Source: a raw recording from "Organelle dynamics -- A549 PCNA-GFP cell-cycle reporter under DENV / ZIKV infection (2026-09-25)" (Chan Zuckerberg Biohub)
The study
Live A549 human lung adenocarcinoma cells with endogenously tagged PCNA-GFP, a reporter of the cell cycle and of S-phase replication foci, were left uninfected (33 fields) or infected at MOI 5 with dengue virus (33 fields) or Zika virus (33 fields). They were seeded at 70,000 per well and imaged in 3D on a correlative label-free and light-sheet microscope.

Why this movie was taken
It is one field of the Zika virus (MOI 5) well, part of a collection for comparing infected and uninfected cells; it was not chosen for what it shows and may be uneventful. Left panel: PCNA fluorescence in white, a projection that may not span the cells' whole depth, reduced in size, with gamma 0.55; the brightest parts can saturate. Right panel: label-free phase of the same field, one plane. No channel reports which cells are infected. 91 frames, 30 min apart, 3 to 48 h after infection; 0.227 µm per pixel. Contrast is fixed across the set; bleaching, drift and focus are uncorrected. Fields of one well can overlap, so they are not independent replicates.

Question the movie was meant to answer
No specific question is stated. What happens to PCNA signal and pattern, cell division, cell shape and cell number over time in the Zika-exposed well, and does it differ from uninfected and dengue wells?

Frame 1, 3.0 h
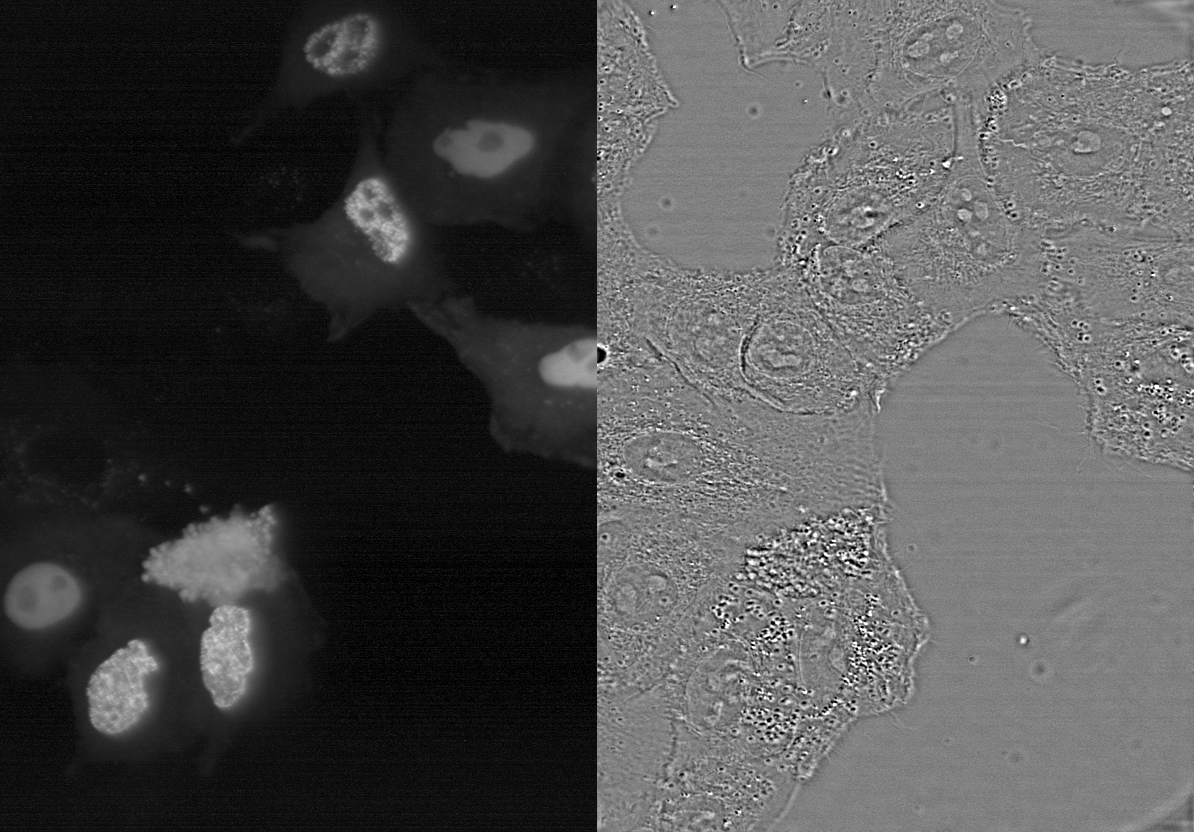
A549 cells are spread as a patchy epithelial sheet with open, cell-free gaps, and each tagged nucleus reports its cell-cycle stage through PCNA. PCNA is the sliding clamp that holds DNA polymerase on its template: it is diffuse in G1 and G2, gathers into replication foci during S phase, and disperses through the cell at mitosis. Zika virus copies its RNA on ER membranes in the cytoplasm, so any effect on PCNA would probably be indirect, through stress, cell-cycle arrest or death. At 3 h, entry and early translation are expected (in Vero cells viral RNA was not detected until 8 h, PMC5915449), but nothing here identifies infected cells.

The population is cycling asynchronously. Four nuclei are replicating DNA: the lower pair carry dense, fine foci throughout, suggesting early or mid S, and their matching patterns could mean sister cells or one binucleate cell. The upper two have foci filling the nucleoplasm around dark, uncopied nucleoli, which fits early S. Three others hold smooth PCNA outside the nucleoli, consistent with G1 or G2. Several nuclei visible in phase have little or no PCNA signal, so tagging or expression is uneven.

Above the lower pair, one cell holds PCNA spread through a knobbly, bleb-edged body with little nuclear contrast. It could be re-spreading after a mitosis, stressed or dying; one frame cannot tell.

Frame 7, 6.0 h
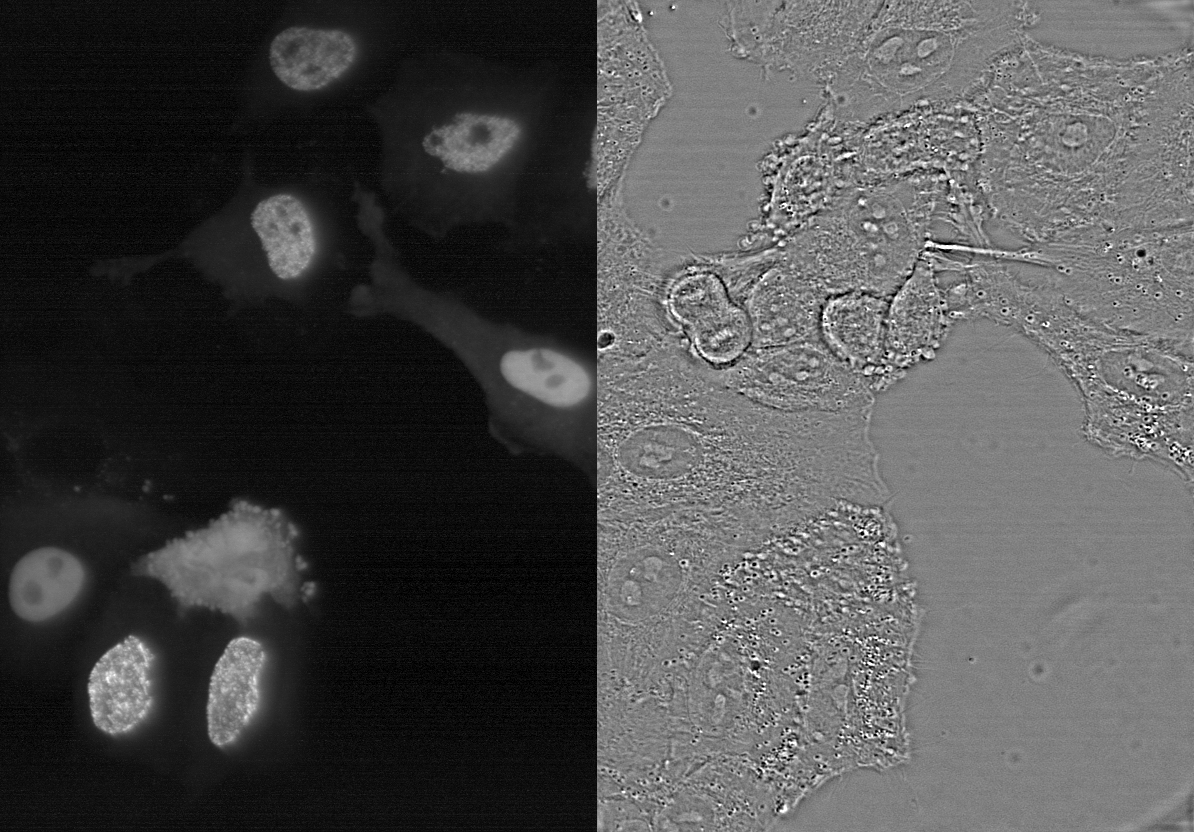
Untagged neighbours in the central cluster are now dividing, so the sheet is still proliferating and no block to division shows by 6 h. One loses its nucleoli by 4 h, rounds by 4.5 h and is two flat nuclei by 5 h. By 5.5 h another has become two small round daughters, which have re-spread with blebbing edges by 6 h. A third, rounded at 5.5 h, is now a flattening pair, and a fourth is pinched into two lobes in cytokinesis.

The upper right nucleus held smooth PCNA until 4 h, then formed foci by 4.5 h. It was therefore in G1 and has entered S phase, as origins fire and clamps load. Its first pattern was coarse, around dark nucleoli, and then became finer, as in the middle nucleus, so both fit early S. The lower pair stay matched as their foci become more discrete, consistent with S progression in sisters or one binucleate cell.

The knobbly cell persists, shifting its edge and fragments but neither rounding, dividing nor breaking up. The elongated tagged cell pushes a branched protrusion among its neighbours.

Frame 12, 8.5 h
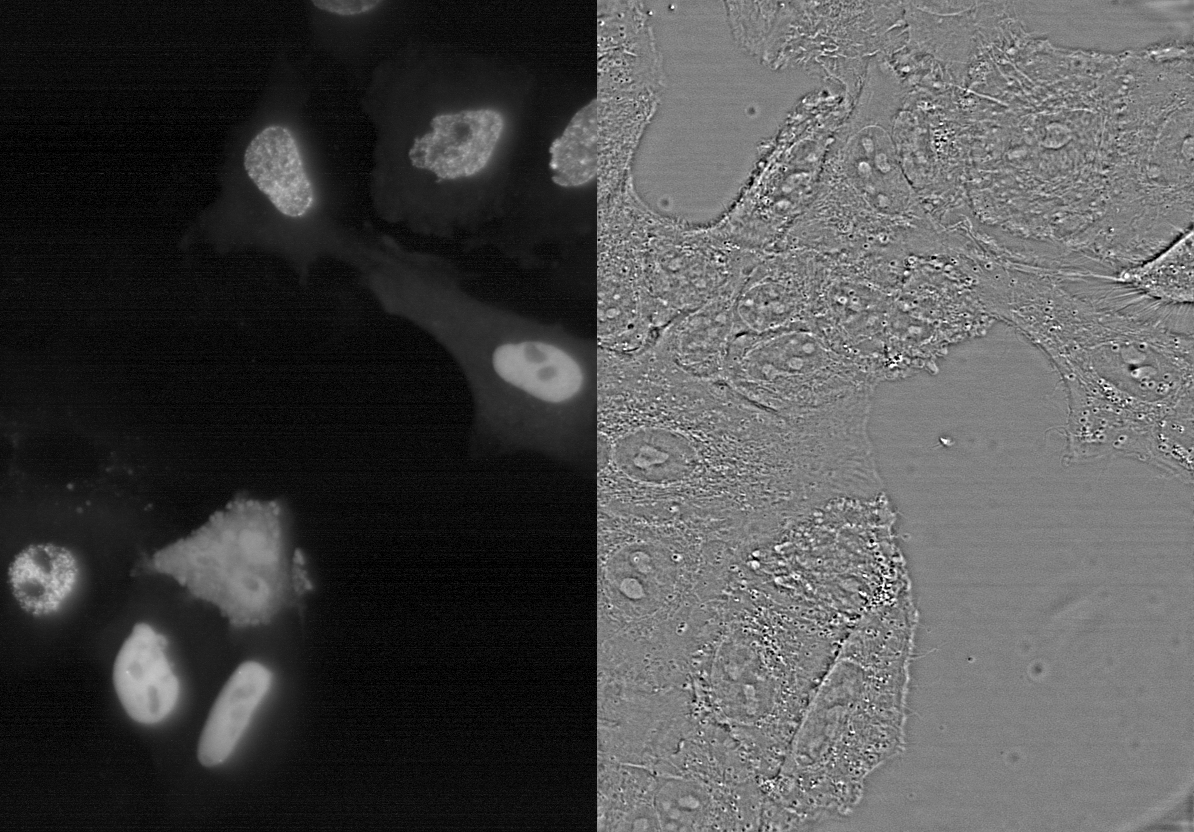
The lower pair has finished replicating its DNA and entered G2. Their PCNA foci coarsened into bright clusters by 7.5 h, dwindled to sparse spots by 8 h and gave way to smooth signal by 8.5 h, as the last heterochromatic regions were probably copied and clamps unloaded. The right nucleus cleared slightly sooner, and a cell border now visible between them favours two sister cells over one binucleate cell.

The nucleus to their left stayed smooth until 7 h, then abruptly formed foci while its diffuse nuclear and cytoplasmic signal fell. It probably entered S, with clamps drawn onto chromatin, though damage-related loading is possible.

The dividing untagged cells have flattened back into the sheet by 7.5 h. The knobbly cell is smoother, with rounded, nucleus-like patches inside that stand out from the cytoplasm, which favours a cell re-spreading and re-importing PCNA over a dying one. The elongated cell, still without foci, now reaches its replicating neighbour. No arrest is evident.

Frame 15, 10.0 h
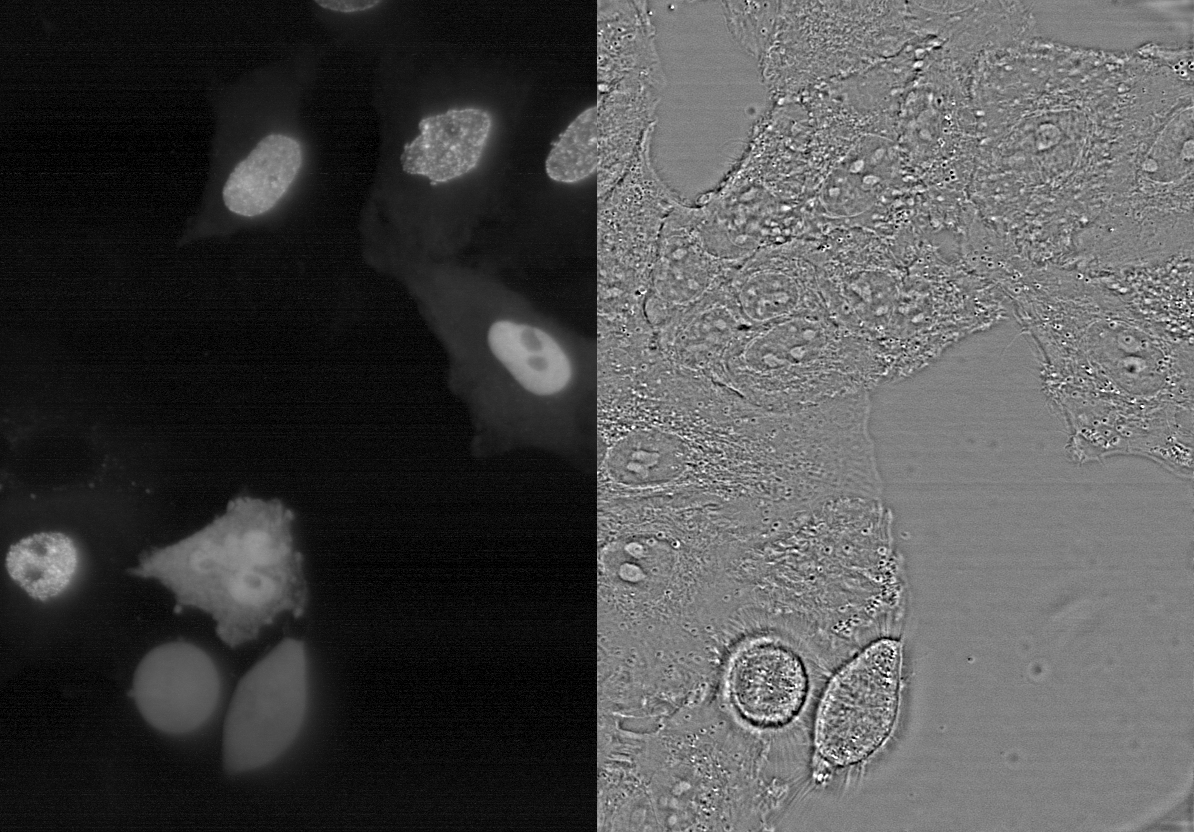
The two sister cells have gone from G2 into mitosis almost together. Both kept smooth nuclear PCNA with dark nucleoli through 9.5 h; by 10 h their nuclear envelopes have broken down, so PCNA spreads evenly through each cell. The dimming is therefore mostly dilution into a larger volume, not loss of protein. One is a sphere ringed by retraction fibres and the other a lemon shape still tethered at its ends, so it is probably slightly behind. Two separate rounded bodies rule out the binucleate-cell reading. A tiny PCNA spot lingered in the left nucleus until 9 h, so clearance was not quite complete at 8.5 h, and G2 lasted only about 1 to 2 h.

The upper middle nucleus has blurred to a fine, nearly smooth texture at 9.5–10 h as the cell changes shape. It has not gained the even signal and dark nucleoli the sisters showed in G2, so it may still be replicating slightly out of focus. The upper right and far left nuclei are still replicating. The knobbly cell persists without dividing, its nucleus-like patches now clearer, perhaps a fragmented nucleus or several nuclei. Exposure to Zika has not stopped mitotic entry.

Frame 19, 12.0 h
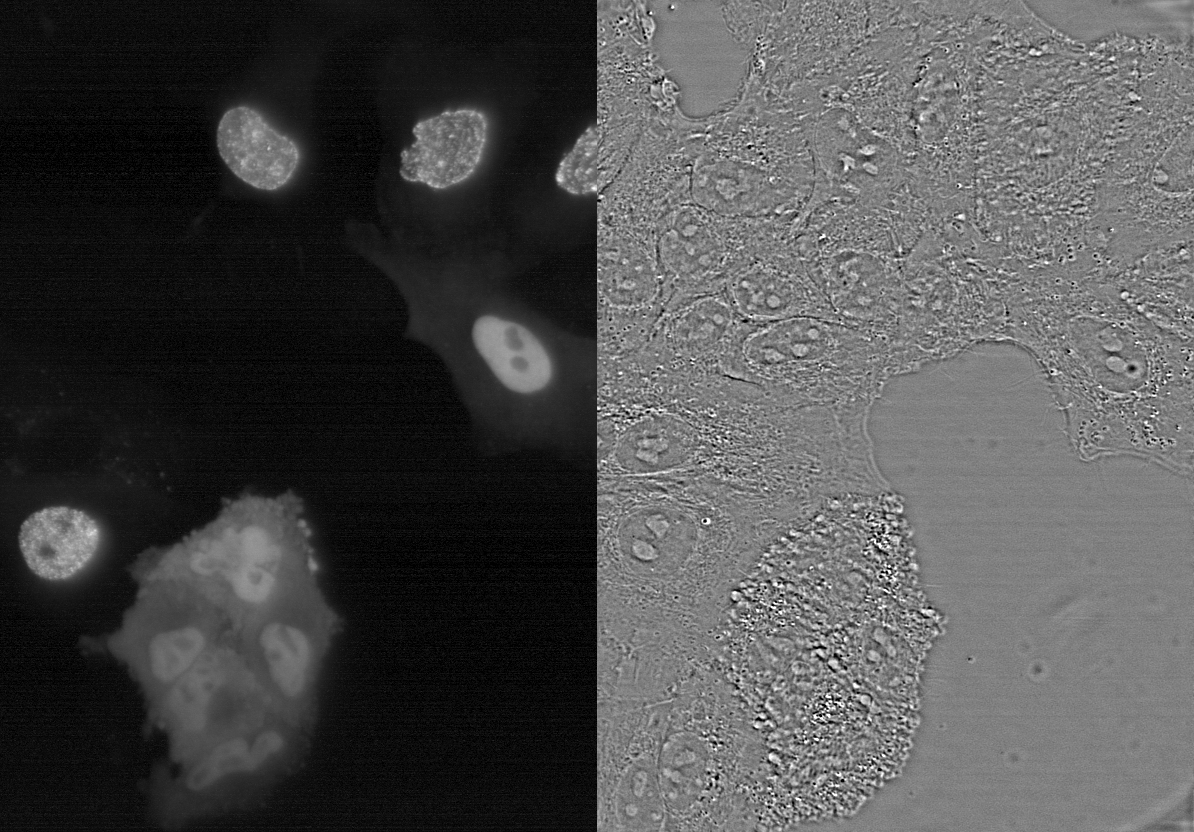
Both sister cells have completed mitosis, making four daughters that are now rebuilding nuclei and entering G1. At 10.5 h there are four blebbing bodies, so anaphase and cytokinesis took less than about 30 min after the 10 h frame. From 11 h the daughters flatten against the knobbly cell, and four pale nuclei emerge as new envelopes form and re-import PCNA. By 12 h the nuclei show dark nucleolar gaps and no foci, but much PCNA remains cytoplasmic, so re-import is probably incomplete.

The upper middle nucleus shows distinct foci again from 10.5 h, with a brightening rim, so it is still in S phase and probably copying chromatin at the nuclear edge, as in mid S. The upper right nucleus and its edge neighbour also show bright peripheral patches, consistent with mid-to-late S. The far left nucleus keeps dense foci.

The knobbly cell still has lobed or multiple nuclei, perhaps from an earlier faulty mitosis. Zika exposure has blocked neither replication nor division in these cells so far.

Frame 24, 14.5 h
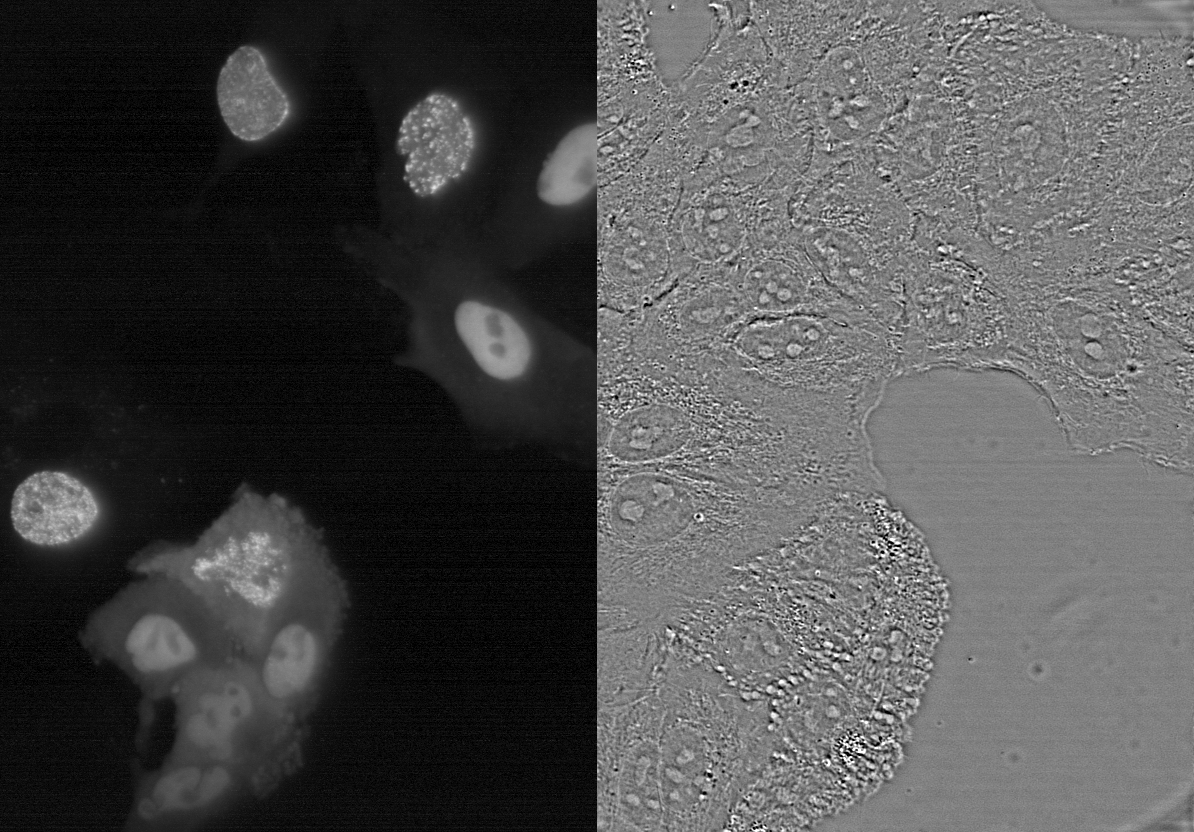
The knobbly cell has entered S phase. Its lobed nucleus or nuclei held smooth PCNA at 12.5 h, then filled with bright foci by 13 h that persist to 14.5 h, so it is alive and cycling. All the lobes switched together, as expected if they share one cytoplasm and its S-phase kinases. A faulty earlier mitosis would fit, though damage-related PCNA loading cannot be excluded.

The nucleus at the right edge has completed replication and entered G2: its coarse foci dwindled by 13 h and were gone by 13.5 h. Its upper right neighbour, about 10 h into S, now carries discrete spots in a darker nucleus, consistent with late S. The upper middle nucleus keeps a fine texture with a brighter rim at least 11.5 h into S, so it is replicating more slowly than its neighbour, which began later.

The four daughters are flattening in probable G1, their smooth nuclei standing out more clearly from the cytoplasm as PCNA import continues. Replication is still starting and finishing at 14.5 h.

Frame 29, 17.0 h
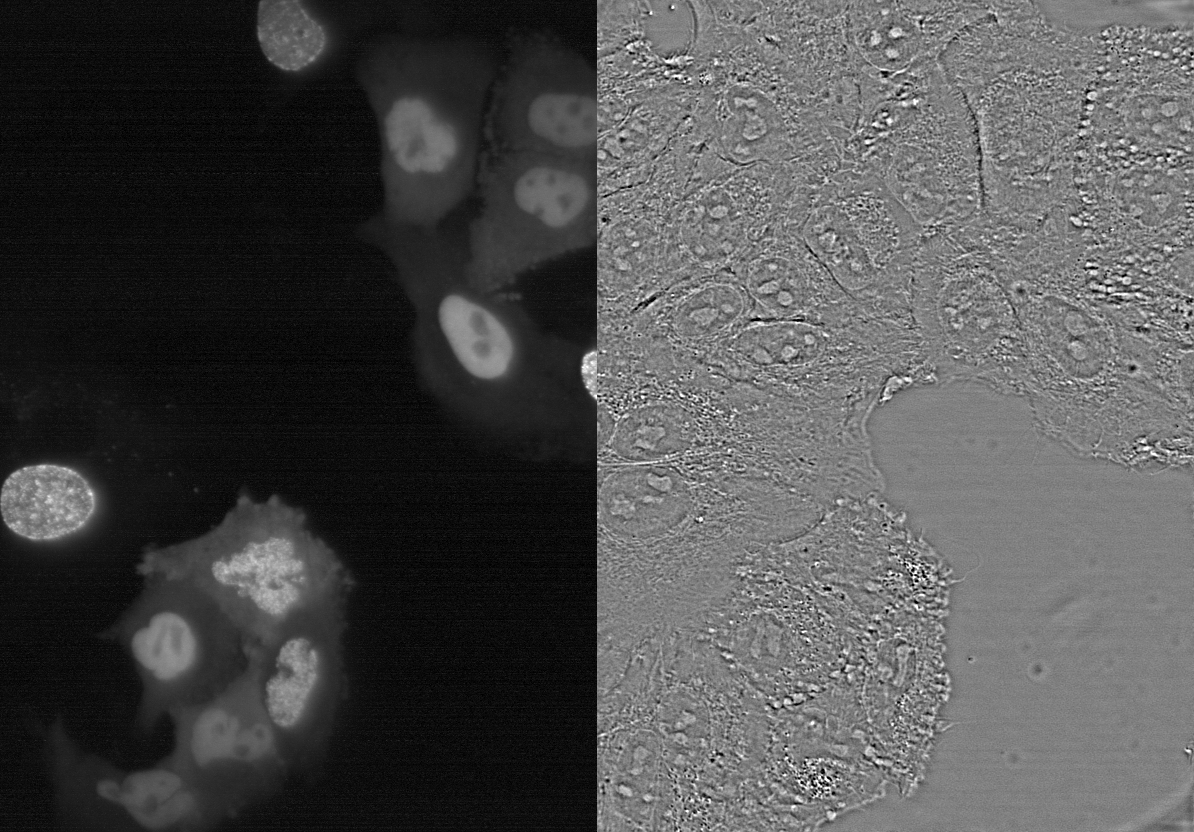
The cycle is still running through S, G2 and M in this Zika-exposed field. The right-edge cell, in G2 since about 13.5 h, rounded up with its PCNA dispersed at 15 h and was two flattening daughters by 15.5 h. Their nuclei brighten against the cytoplasm to 17 h as new envelopes re-import PCNA.

Its upper right neighbour kept discrete foci to 15 h and cleared abruptly by 15.5 h, confirming late S and giving it an S phase of roughly 11 h. At 17 h its nucleus is suddenly scalloped and dimmer while its cytoplasm brightens. The envelope is probably breaking down at mitotic entry, but the cell has not rounded, so rupture in interphase remains possible.

One of the four earlier daughters formed foci by 15 h, probably entering S after only about 4.5 h; the other three remain smooth, so their G1 lengths differ. The knobbly cell and far left nucleus are still replicating. The elongated cell has shown no foci since 3 h, suggesting a long G1 or G2, or quiescence.

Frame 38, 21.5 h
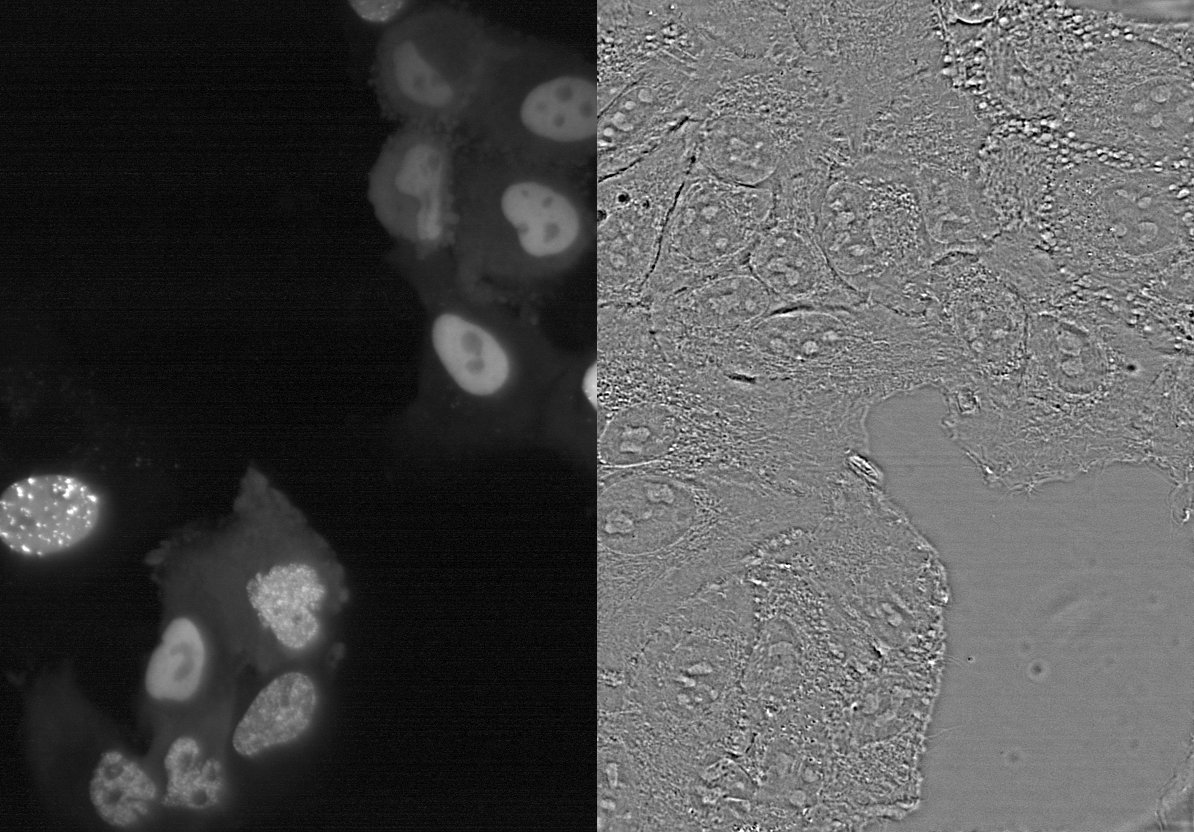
The cell with the scalloped nucleus was entering mitosis, so interphase rupture is now unlikely: it is pinched into two lobes at 18 h and separated by 18.5 h, after only about 2 h in G2. Its daughters are flattening in probable G1, but their nuclei still barely stand out from the cytoplasm 3 h later. PCNA import may therefore be slower than in the right-edge daughters, whose nuclei have expanded and brightened.

Of the four earlier daughters, the lowest formed foci by 20 h and its neighbour by 21 h, giving them G1 phases of roughly 9 to 10 h. Three of the four are now replicating, while the last stays smooth.

The far left nucleus, about 14 h into S, coarsened its fine foci by 20–21 h into fewer bright clusters, as expected when late-replicating heterochromatin is copied. Its S phase is longer than its neighbour's 11 h, but virus need not be the cause. The knobbly cell keeps replicating as its lobes draw together. The elongated cell still shows no foci.

